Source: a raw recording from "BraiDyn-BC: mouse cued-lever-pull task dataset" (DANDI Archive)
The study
25 mice were trained over 15 sessions to pull a lever for water while calcium activity was imaged across the dorsal cortex; the same mice were also imaged at rest and during sensory stimulation. The collection links cortex-wide activity to movement and learning.

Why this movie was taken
It is a resting-state recording made after training day 7, with the mouse satiated: awake, head-fixed female VG1-GC#122 (VGluT1-Cre::Ai162, 164 days old), no tones or rewards, lever free to pull. GCaMP6s in excitatory neurons reports population activity through the intact skull, not single cells. Left panel: blue-excited fluorescence, fixed contrast. Right panel: blue minus violet dF/F against each pixel's 25th percentile in this clip, -5.7% (black) to +43.8% (white); some blood-flow signal may remain on vessels. Olfactory bulbs at top, visual cortex at bottom, left hemisphere on the left. 199 frames, 0 to 59.4 s, each averaging 9 raw frames (about 0.3 s), so faster events are blurred. No scale recorded. An excerpt not chosen for its content. Lever pulls: 6.2-6.5, 19.2-19.9, 50.6-50.9 s; licks: 50.5, 53.7-54.0 s. Body movement (session average 1): 1.5 at 6-8 s, 1.2 at 20-22 s, 3.2 at 48-50 s, 2.0 at 50-52 s.

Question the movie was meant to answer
How does activity across the dorsal cortex vary in an awake mouse outside the task, and does it relate to spontaneous movement?

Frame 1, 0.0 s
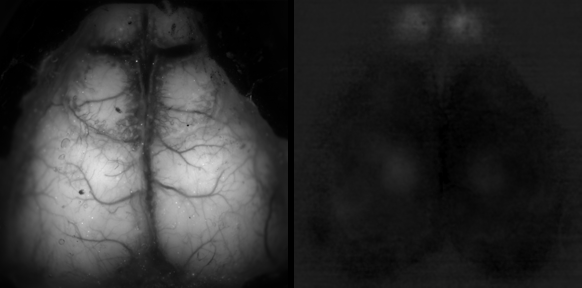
The dorsal cortex of this awake mouse is a sheet of connected areas: motor regions in front, somatosensory regions behind and lateral to them, retrosplenial cortex along the midline and visual cortex at the back. Callosal axons and shared thalamic and neuromodulatory input tend to make the two hemispheres rise and fall together. When excitatory neurons fire, calcium enters and GCaMP6s brightens, then decays over roughly a second, so each patch reports the pooled activity of many cell bodies and their neuropil. Surface vessels and the midline sinus absorb light and stand out dark in the raw fluorescence. With the mouse satiated and no cues, the recording asks which fluctuations arise spontaneously, and which accompany movement.

At this moment the cortex is quiet: most of it sits at or slightly below its own 25th-percentile level. A weak, roughly symmetric pair of patches, stronger on the left, remains more active in mid-posterior medial cortex, probably the hindlimb or trunk somatosensory area. The olfactory bulbs are clearly above their baseline while the cortex is not, so the two are uncoupled here; VGluT1-expressing mitral and tufted cells driven by odour or sniffing could explain this, though residual blood-flow signal is possible. No lever pull or lick is logged now.

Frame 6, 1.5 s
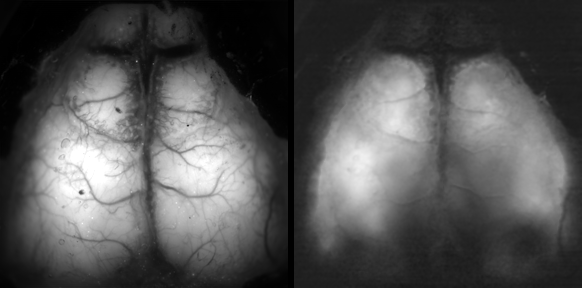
A large, bilateral sensorimotor event has just ignited. The medial somatosensory patches fade by about 0.6 s; by 0.9 s excitatory populations in frontal motor and lateral somatosensory cortex are weakly active, more on the left. That activity barely grows until 1.2 s, then within about 0.3 s GCaMP6s rises steeply across both regions, reaching about 36% in left lateral somatosensory cortex, probably the barrel field. Raw fluorescence brightens there too, and so fast a rise favours calcium influx over blood flow.

The weak precursor in the same areas suggests that reciprocal motor–somatosensory connections, callosal axons and shared thalamic drive recruited the network together. Retrosplenial and visual cortex stay low, so this is not a uniform, cortex-wide arousal signal. The olfactory bulbs do not join; they stay a few percent above baseline and sink slightly. No lever pull or lick is logged, and body movement is only about half the session average, so a postural movement is unlikely to drive it; whisking or facial movement too small for the load sensor could contribute, as could purely internal activity.

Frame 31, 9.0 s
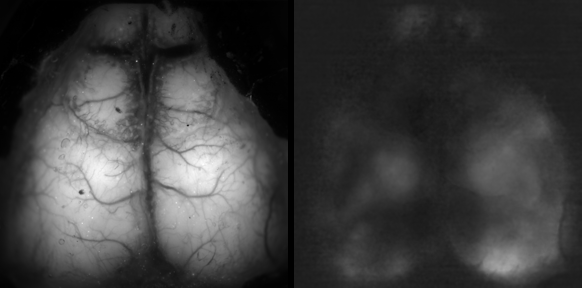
The cortex moves through distinct network states around the first lever pull. By 2.7 s the sensorimotor event has collapsed below baseline almost everywhere. From 3.0-3.3 s lateral visual, retrosplenial and, briefly, medial frontal areas become active on both sides while somatosensory cortex is strongly low, so these networks can alternate. This posterior state lasts almost three seconds, far longer than one burst. By 5.4 s, before the pull at 6.2-6.5 s, frontal and anterolateral motor areas join it; this could be preparation, but one pull cannot separate it from spontaneous fluctuation.

At 6.3-6.6 s activity is broad and somatosensory cortex has recovered, as body movement rises above its average. The midline sinus itself brightens with almost no image shift, so that signal is probably a blood or depth change, not neurons. By 7.8 s frontal and retrosplenial activity has dropped, leaving a bilateral diagonal band that probably follows the limb map in somatosensory cortex, consistent with touch and proprioceptive feedback. The band is no stronger on the left, opposite the trained right forelimb, so general body movement fits better than that paw alone. At 9.0 s the band fades, more on the left, while right posterior visual cortex grows more active, so the hemispheres are not locked together. The olfactory bulbs dip at 5.4 s and recover with the pull, at 6.3-6.6 s.

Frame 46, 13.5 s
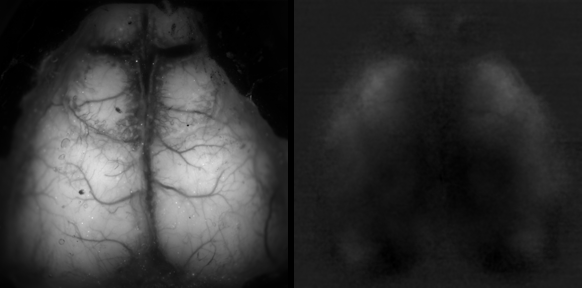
Excitatory networks fire two brief, bilateral bursts separated by a quiet spell, with no pull or lick logged for either. Visual activity first grows on both sides at 9.3 s, still stronger on the right; by 9.6 s most of the cortex joins, and at 9.9 s the burst peaks in left lateral somatosensory cortex, well above the right, while retrosplenial cortex lags. The hemispheres therefore fire together without firing equally. By 10.5 s GCaMP6s has collapsed, so firing must have dropped sharply; nearly the whole cortex is below baseline at 10.8-11.1 s, and medial and posterior cortex still is at 12.0 s.

By 12.6 s a second burst ignites in frontal motor and lateral somatosensory cortex, strongest frontally, while posterior cortex stays low. It resembles the 1.5 s event but is weighted further forward, so a similar anterior network may be recruited repeatedly, perhaps by thalamic drive. Body movement is at its lowest here, about 0.4 of the session average, so only a small facial or whisker movement could be involved. At 13.5 s only anterolateral motor cortex remains weakly active. The olfactory bulbs dip around 10.5–11.1 s and weakly recover by 12.9 s, after the first burst and during the second.

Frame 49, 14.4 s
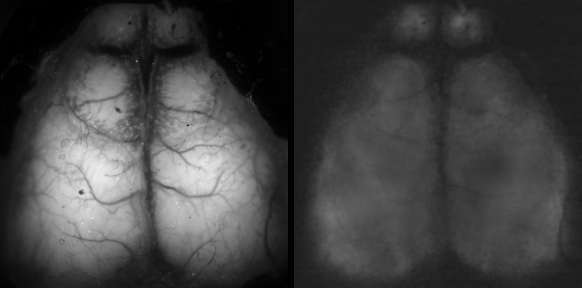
Almost the entire dorsal cortex discharges together in a single bilateral event. At 13.5 s only anterolateral motor cortex and faint posterolateral visual patches were above baseline; by 13.8 s GCaMP6s is at the top of the range in posterolateral cortex and around 36% in frontal cortex, including retrosplenial and visual areas that had just been low. The medial somatosensory patch on the right is recruited less. About 0.3 s per frame is too coarse to show where it began.

Raw fluorescence brightens strongly over cortex while the olfactory bulbs hardly change, which argues against an illumination flash. The signal falls by about 40% by 14.1 s and is only modestly raised at 14.4 s, suggesting a brief volley rather than sustained firing. No pull or lick is logged and body movement stays at about half the session average, so a startle of the body is unlikely; a change in internal state could drive it. Brief, large, bilaterally symmetric interictal-like events are known in some GCaMP6 transgenic lines, usually weaker in visual cortex [PMC5604087]; that remains possible without electrical recording, although visual cortex is among the strongest areas here. The bulbs brighten as cortex fades, perhaps from sniffing or delayed feedback.

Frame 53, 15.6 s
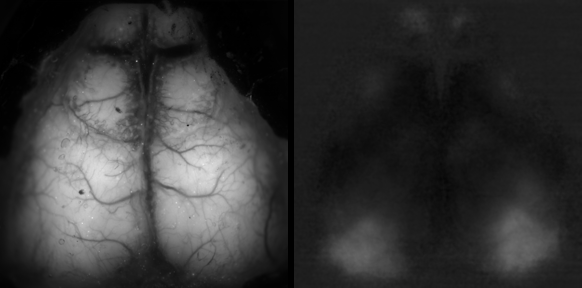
After the near-global discharge, most of the cortex falls silent while visual cortex becomes active alone. Sensorimotor and retrosplenial populations decline until about 15.3 s, when frontal and lateral areas are well below baseline; the medial somatosensory patches are less depressed. Depression does not simply follow how strongly an area fired: lateral visual cortex peaked highest at 13.8 s yet never falls below baseline. Local inhibition and continued input to visual cortex probably matter more than potassium currents or synaptic depression left by the volley. Imperfectly corrected blood-volume increase could deepen the dip.

Posterolateral visual areas, reduced but still active at 14.7 s, brighten by 15.0 s, more on the right, dip slightly, and by 15.6 s are broadly active on both sides. GCaMP6s rising here as it falls elsewhere implies renewed firing, not slow decay. With no cue given, thalamic input, eye movement or internal drive are candidates. Anterolateral motor cortex weakly recovers at 15.6 s, with no pull or lick logged. The olfactory bulbs fade after 14.7 s, so their brightening was a transient trailing the cortical event.

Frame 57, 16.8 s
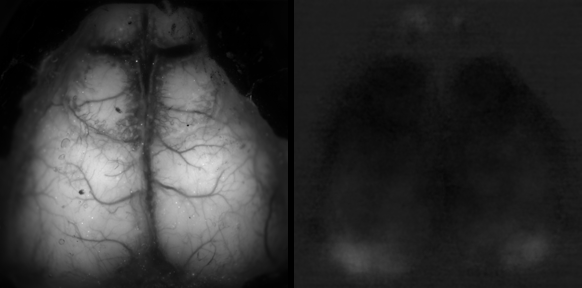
Nearly the whole dorsal cortex discharges again about 2.1 s after the previous global event. At 15.6 s only visual cortex is clearly active; by 15.9 s both hemispheres are strongly above baseline, including sensorimotor and retrosplenial areas that had just been depressed. Any refractory state had therefore largely lifted within two seconds. GCaMP6s peaks in visual cortex, more on the right, and in left lateral somatosensory cortex. Visual activity may have seeded the volley through corticocortical or thalamic loops, or residual calcium may simply have added to it.

The signal roughly halves by 16.2 s, nears baseline by 16.5 s and is below it in most areas, frontal cortex most, by 16.8 s; only a posterior visual remnant persists. Such rapid loss implies a brief synchronous volley, possibly steepened by blood-flow residue. Recurrence without a pull or lick, and with body movement still at about half the session average, points to an internally generated event, either interictal-like or the synchronous firing of a resting cortex, rather than to a body movement. The olfactory bulbs stay weakly active, without the clear rebound seen earlier.

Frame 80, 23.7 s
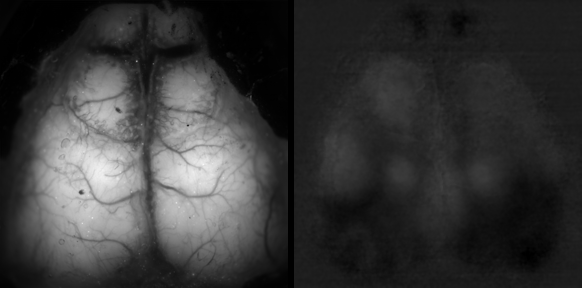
The second lever pull moves the cortex from a sensorimotor state into sustained somatosensory activity. By 18.0 s, before the pull at 19.2-19.9 s, frontal and somatosensory populations are active while retrosplenial and posterior cortex is low. Retrosplenial and visual areas were active before the first pull, so the two pulls share no single preceding pattern. At pull onset, activity extends through frontal and lateral cortex; the bright midline sinus and its side branches again look like motion or blood-flow residue.

By 20.4 s the somatosensory map stands out, with separate visual patches. Frontal activity is largely gone by 21.3 s, but somatosensory activity outlasts the pull to 22.5 s, more on the right. That is long for GCaMP6s decay alone, so firing probably continued, driven by touch, posture or whisking. This repeats the first post-pull sequence and supports sensory feedback, although the earlier start means feedback cannot explain all of it.

By 23.7 s only weak medial somatosensory, left frontal and left lateral patches remain. The olfactory bulbs, active from 20.4 to 22.5 s, fall below baseline, perhaps as sniffing ends.

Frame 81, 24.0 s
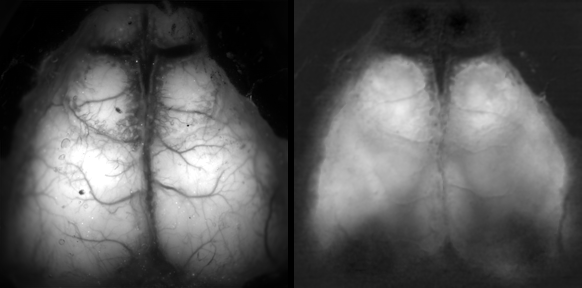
Frontal and somatosensory cortex discharge together in a steep bilateral burst that largely spares visual cortex. Within one frame interval, about 0.3 s, GCaMP6s climbs from near baseline to high levels, strongest in frontal motor areas at about 30% and next across somatosensory cortex, more on the left. Retrosplenial cortex joins at about half that level. The weak left frontal and left lateral patches at 23.7 s lie within the strongly recruited territory, so they may have been its precursor, as before the 1.5 s event; the medial somatosensory patches no longer stand apart.

Visual areas were below baseline beforehand and remain low, whereas visual cortex took part in the 13.8 and 15.9 s volleys. This burst therefore resembles the frontally weighted one at 12.6 s, but is stronger and broader in somatosensory and retrosplenial cortex, suggesting that large events recruit different subnetworks. No pull or lick is logged and body movement is only half the session average, so shared thalamic drive or interictal-like synchrony explain it better than a body movement; a small facial movement cannot be excluded. The olfactory bulbs stay below baseline, against a global illumination change.

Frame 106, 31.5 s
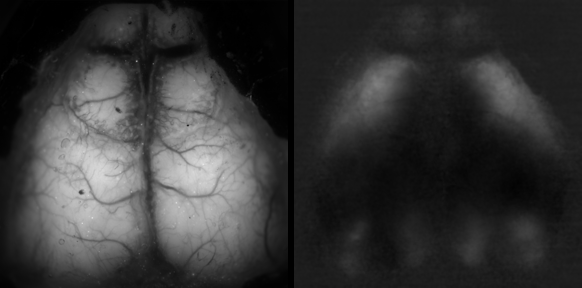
The cortex again alternates between sensorimotor and visual networks and fires two broad volleys, at 27.0 and 30.3 s. By 25.2 s the frontal burst is gone and somatosensory cortex is below baseline, while visual areas are weakly active on both sides, as after 13.8 s. Left visual cortex then climbs to about 30% by 26.4 s, far above the right, the reverse of earlier asymmetries; lateralised visual input or local internal drive could explain it. At 27.0 s nearly all of the cortex joins at about 20-25%, except right visual cortex, while the left visual signal is already falling.

After a quiet state at 27.6-28.2 s, posterior cortex leads again, now mainly on the right, with weaker medial frontal and lateral activity by 29.1 s. By 30.0 s only visual cortex is strongly active; at 30.3 s a near-global event follows, in which GCaMP6s reaches the top of the range in left somatosensory cortex while visual and retrosplenial areas reach about half as much. Local visual activity thus precedes both volleys, without being where they are strongest. No pull or lick is logged and body movement is about half the session average, so internal drive or interictal-like synchrony are likelier than body movement.

By 31.5 s most cortex is depressed, but anterolateral motor areas stay active on both sides, as after the 12.6 s burst. Weak paired posterior patches probably mark visual areas. The olfactory bulbs recover slightly.

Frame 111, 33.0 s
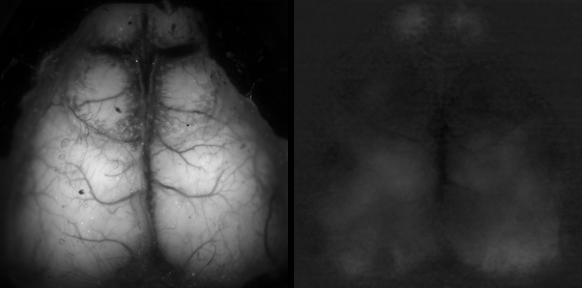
The cortex fires another near-global volley about 1.8 s after the one at 30.3 s, so the deep depression lifted quickly. By 31.8 s the silent somatosensory and retrosplenial areas are back slightly above baseline, anterolateral motor activity has weakened, and right visual cortex is active while left visual cortex is low. At 32.1 s GCaMP6s surges in both hemispheres, peaking in left somatosensory cortex, but left visual cortex is largely spared. A shared drive must therefore be gated locally, perhaps by inhibition there. Because the peak is not in the visual area active beforehand, this event gives little support to visual seeding.

The signal roughly halves by 32.4 s and nears baseline by 32.7 s, again a brief volley, with blood-flow residue possibly steepening the fall. By 33.0 s frontal cortex has returned to baseline; weak somatosensory and right visual activity remains. The olfactory bulbs brighten by a few percent only then. No pull or lick is logged and body movement stays below average at 0.6, so internal synchrony, interictal-like or otherwise, is likelier than a body movement.

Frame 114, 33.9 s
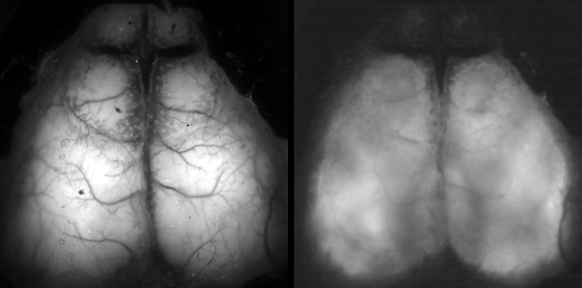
The cortex fires a third near-global volley, about 1.8 s after the one at 32.1 s and at the same spacing as the pair before it. By 33.3 s, excitatory populations fall below baseline, most deeply in frontal cortex, and by 33.6 s only posterolateral patches on both sides remain near it. Within about 0.3 s GCaMP6s then jumps across both hemispheres, so deep suppression does not prevent recruitment and, with raw fluorescence rising too, calcium influx is the best explanation.

The rise is strongest in left posterolateral cortex, along the right lateral margin and in right visual cortex; posteromedial areas lag. Left visual cortex, spared at 32.1 s, now joins, so its gating changes between volleys. The left posterolateral remnant overlaps the later peak, a possible but unproven seed.

Two equal intervals are too few to show a rhythm, but they suggest that the network needs one to two seconds to recover before it can fire again, whether the events are interictal-like or the synchronous firing of a quiet, drowsy mouse. No pull or lick is logged and body movement is below average. The olfactory bulbs hardly change as cortex fires.

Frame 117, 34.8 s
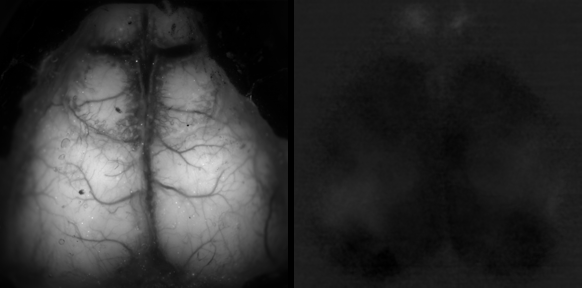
The third volley shuts down and leaves almost the whole cortex silent, but areas switch off at different rates. At 34.2 s excitatory populations still hold about two-thirds of their peak signal, strongest in lateral somatosensory cortex and the left posterolateral patch, while posteromedial and visual areas have halved. Most of the remaining GCaMP6s signal goes by 34.5 s. Some firing may have continued before stopping, although a volley that began late within its 0.3 s frame would also seem to fall slowly at first.

By 34.8 s most cortex is below baseline, with visual cortex deeply low on both sides. No visual handover follows, unlike after 13.8 s. The left posterolateral patch, among the strongest at the peak, stays closest to baseline, so again depression does not scale with prior firing; local inhibition or continued input may matter more.

The olfactory bulbs change by only about 1% as cortex falls, without the rebound seen after 13.8 and 32.1 s, so any link to the volleys through breathing or feedback is not consistent. No pull or lick is logged and body movement is below average.

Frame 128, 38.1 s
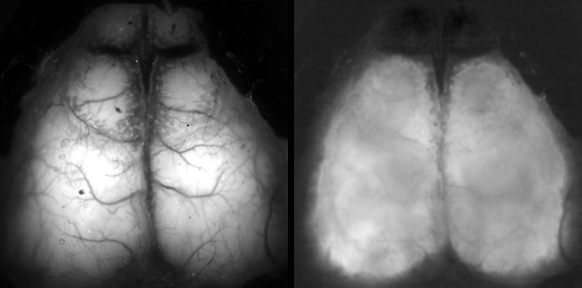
Visual cortex fires a strong burst on its own, and then nearly the whole dorsal cortex discharges together. Weak somatosensory activity at 35.4 s gives way by 36.0 s to medial frontal, lateral somatosensory and retrosplenial activity. By 36.6 s visual areas rise on both sides, reaching about 30% at 36.9 s while neighbouring somatosensory cortex stays dark. Strong firing there thus need not spread, probably because inhibition or weak drive holds somatosensory cortex silent.

At 37.5 s the visual signal has largely decayed, and frontal and retrosplenial populations are moderately active. Within 0.6 s everything rises steeply, including the medial somatosensory patches that had been darkest. Visual activity may prime this volley, as perhaps at 15.9 s, but its earlier decline argues against simple outward spread. The 4.2 s gap since 33.9 s shows that the volleys keep no fixed interval. The olfactory bulbs fall below baseline by 36.6 s, before the volley. No pull or lick is logged and body movement stays below average, at 0.5-0.7, which favours internal drive or interictal-like synchrony over a body movement.

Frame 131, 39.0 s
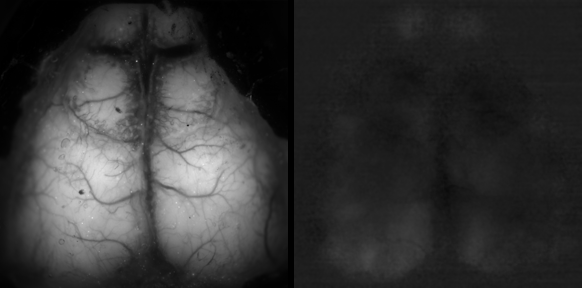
The volley ends almost as synchronously as it began: excitatory populations in both hemispheres fall quiet together, with no wave of shutdown resolvable at 0.3 s per frame. GCaMP6s signal drops by nearly half by 38.4 s, is only weakly raised by 38.7 s and is near or below baseline by 39.0 s. Firing probably stopped at or just after the peak, with blood-flow residue possibly steepening the fall.

Frontal and anterior sensorimotor cortex dip lowest, while paired posteromedial patches, probably medial visual cortex, stay slightly active. They are still dimming, so this is slower decay or lingering firing, not a renewed visual burst. After 33.9 s visual cortex was among the most depressed, so which areas recover first varies between volleys.

The olfactory bulbs, slightly below baseline through the volley, return to about 2% above it from 38.7 s, too small a change by itself to show a link through breathing or feedback. No pull or lick is logged.

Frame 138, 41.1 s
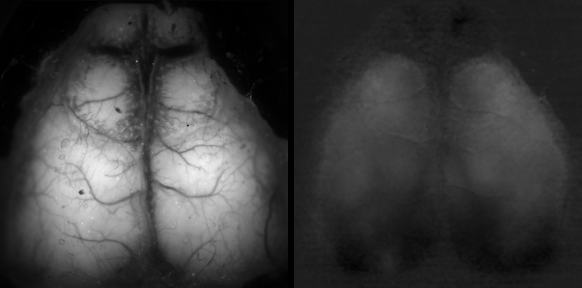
The cortex moves from post-volley silence into a sustained sensorimotor state while visual cortex is suppressed. At 39.3 s nearly all areas are below baseline and the posteromedial visual patches are fading, so they were a remnant rather than a new burst. By 39.6 s medial somatosensory populations recover first, more broadly on the right, while left lateral cortex stays low. By 40.2 s activity covers frontal and somatosensory cortex on both sides, ending abruptly at deeply depressed visual areas, especially the right.

GCaMP6s then holds a plateau of about 5-10% to 41.1 s instead of collapsing within 0.6 s, so firing probably continues at a modest rate, unlike in the brief volleys. Activity becomes more frontal and anterolateral, retrosplenial cortex recovers to its baseline, and visual depression eases. Body movement falls from 0.7 to 0.5 of the session average and no pull or lick is logged, so this state does not need overt movement; whisking too slight for the load sensor remains possible. The olfactory bulbs, weakly active until 39.6 s, fade as this state builds.

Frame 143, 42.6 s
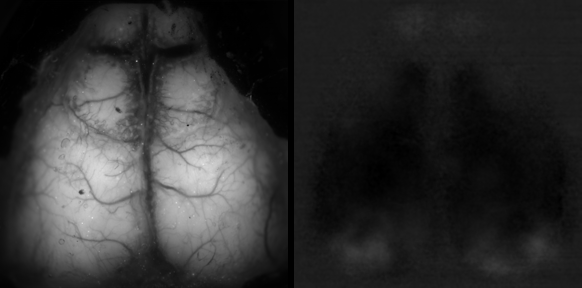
The sustained sensorimotor state ends in a steep bilateral volley, and activity then passes to visual cortex. Within about 0.3 s excitatory populations in frontal and somatosensory cortex jump from a moderate plateau to about 27-38% in GCaMP6s at 41.4 s, highest in right anterolateral cortex, while visual cortex stays low. The plateau looked unlike a volley, but it led straight into one, so it may have been a build-up.

The signal falls by about half at 41.7 s and is weak by 42.0 s. Anterolateral motor cortex shuts off last, still faintly active at 42.3 s, as after the 12.6 and 30.3 s events. Visual areas reach their lowest as the volley fades, then recover first on the left; by 42.6 s both sides are weakly active while other cortex is depressed. Visual cortex hardly fired in the volley, so this is renewed firing, probably release from inhibition or fresh thalamic drive. The olfactory bulbs rise briefly by a few percent at 41.7 s. No pull or lick is logged, and body movement is about half the session average.

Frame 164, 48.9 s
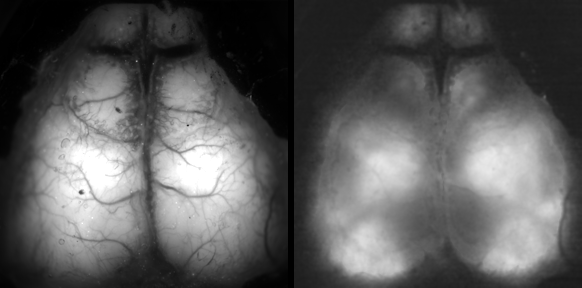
The cortex fires another frontal volley with visual activity before and after it, then enters a sustained state that coincides with the strongest logged body movement. Right visual cortex builds alone from 42.9 to 43.5 s, to about 20%, while the left stays low. At 43.8 s GCaMP6s peaks in anterolateral motor cortex on both sides, above 40%; right visual cortex keeps its earlier level and the left stays low. The volley is gone by 44.7 s, and right visual cortex rises again from 45.0 s, with weaker left activity, while sensorimotor areas are deeply depressed until about 45.6 s.

By 46.8 s left lateral somatosensory populations join visual cortex. Activity then builds over about two seconds, and by 48.9 s is strong in medial somatosensory cortex, probably limb and trunk areas, and visual cortex. Medial frontal patches are weaker, and posteromedial cortex, including retrosplenial areas, lags. This slower, area-specific rise fits movement-related touch and proprioception plus arousal; in other mice, locomotion raises visual responses [PMC3661981]. Movement averages 0.9 at 46-48 s and 3.2 at 48-50 s, so the rise, under way by 47.7 s, begins around or slightly before the main movement; two-second bins cannot fix the order.

The olfactory bulbs brighten with the cortex, perhaps through sniffing. The next pull is still 1.7 s away.

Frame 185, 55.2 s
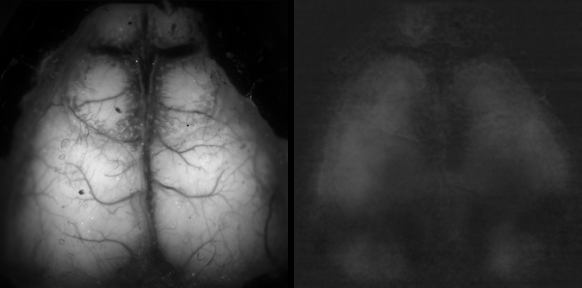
The cortex holds its movement-related state through the third pull, then narrows to somatosensory cortex before falling quiet. Medial somatosensory populations stay strongly active from 48.9 to 51.0 s, much longer than the brief volleys, so firing was probably sustained. Their signal and visual activity were both declining by 50.1 s, before the pull at 50.6-50.9 s. With the pull, from 50.7 s, activity steps up in forelimb and lateral somatosensory cortex, from about 19% to 34%, and in frontal motor cortex, equally on both sides although the trained paw is the right one.

By 52.2 s only the bilateral diagonal somatosensory band stands out. It has now followed all three pulls, strengthening the case for touch and proprioceptive feedback, although body movement and somatosensory activity preceded this pull.

After a weak state at 53.1 s, somatosensory and frontal populations are moderately active again at 54.0-54.3 s, with a broad left and a smaller right visual patch. Licks at 53.7-54.0 s could contribute orofacial input, but similar events occurred without licks. By 55.2 s weak frontal and lateral activity remains, while medial areas are quiet. The olfactory bulbs fade after 51.0 s along with cortex and body movement, without a clear rebound.

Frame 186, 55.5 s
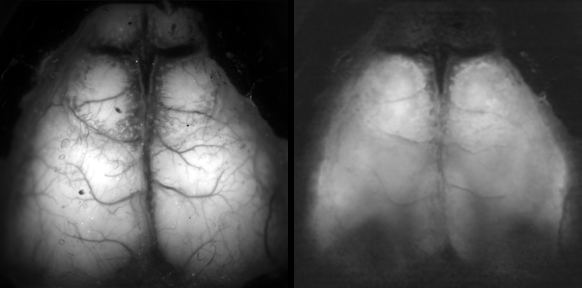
Frontal and somatosensory cortex fire another steep bilateral volley, while most of visual cortex stays out of it. Within about 0.3 s, GCaMP6s climbs from weak frontal and lateral activity to about 30-33% in frontal motor cortex, slightly more on the left, and 22-27% across somatosensory cortex. The previously quiet medial somatosensory areas rise almost as high as the lateral ones, and retrosplenial cortex joins at about half the frontal level. The weak frontal and lateral activity at 55.2 s lay within the territory that then fired hardest, as before the 1.5 and 24.0 s events, which fits a build-up in a reciprocally connected network.

Paired visual patches were also weakly active beforehand, yet they do not grow. Weak prior activity is therefore not enough for recruitment; local inhibition or missing thalamic drive probably holds visual cortex back. The olfactory bulbs do not change as cortex fires. No pull or lick is logged and body movement has dropped back below its average, so internal drive, interictal-like or otherwise, is likelier than a body movement.

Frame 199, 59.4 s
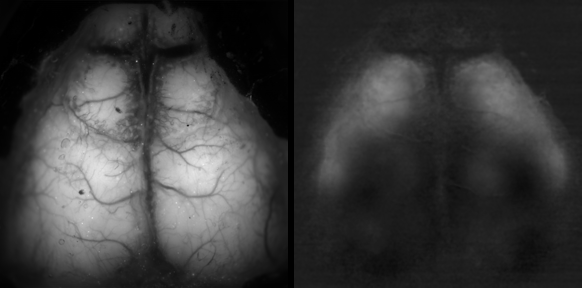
The cortex hands activity to visual areas once more, fires a final near-global event, and ends with only anterior and lateral networks active. By 56.4 s the frontal volley is gone, and visual cortex was deeply low as it faded; by 56.7 s visual areas are active on both sides while somatosensory cortex is silent. Right visual activity fades by 57.6 s as the left strengthens alongside a right medial somatosensory patch, so callosal coupling does not enforce symmetry.

At 58.5 s excitatory populations almost everywhere fire a steep volley of about 15-27% within 0.3 s, strongest in right visual and left anterolateral motor cortex, with patches of lateral somatosensory cortex that were depressed beforehand lagging. By 59.4 s medial and posterior cortex has fallen quiet, but GCaMP6s in anterolateral motor cortex, after dipping, rises again to about 17%, which implies renewed firing there and, more weakly, along both lateral margins. The olfactory bulbs stay near baseline.

No pull or lick is logged, and body movement is about half the session average. Across this minute, sustained somatosensory activity accompanied movement, whereas every brief volley came while body movement was below its average, which favours internal drive or interictal-like synchrony over unnoticed body movement.

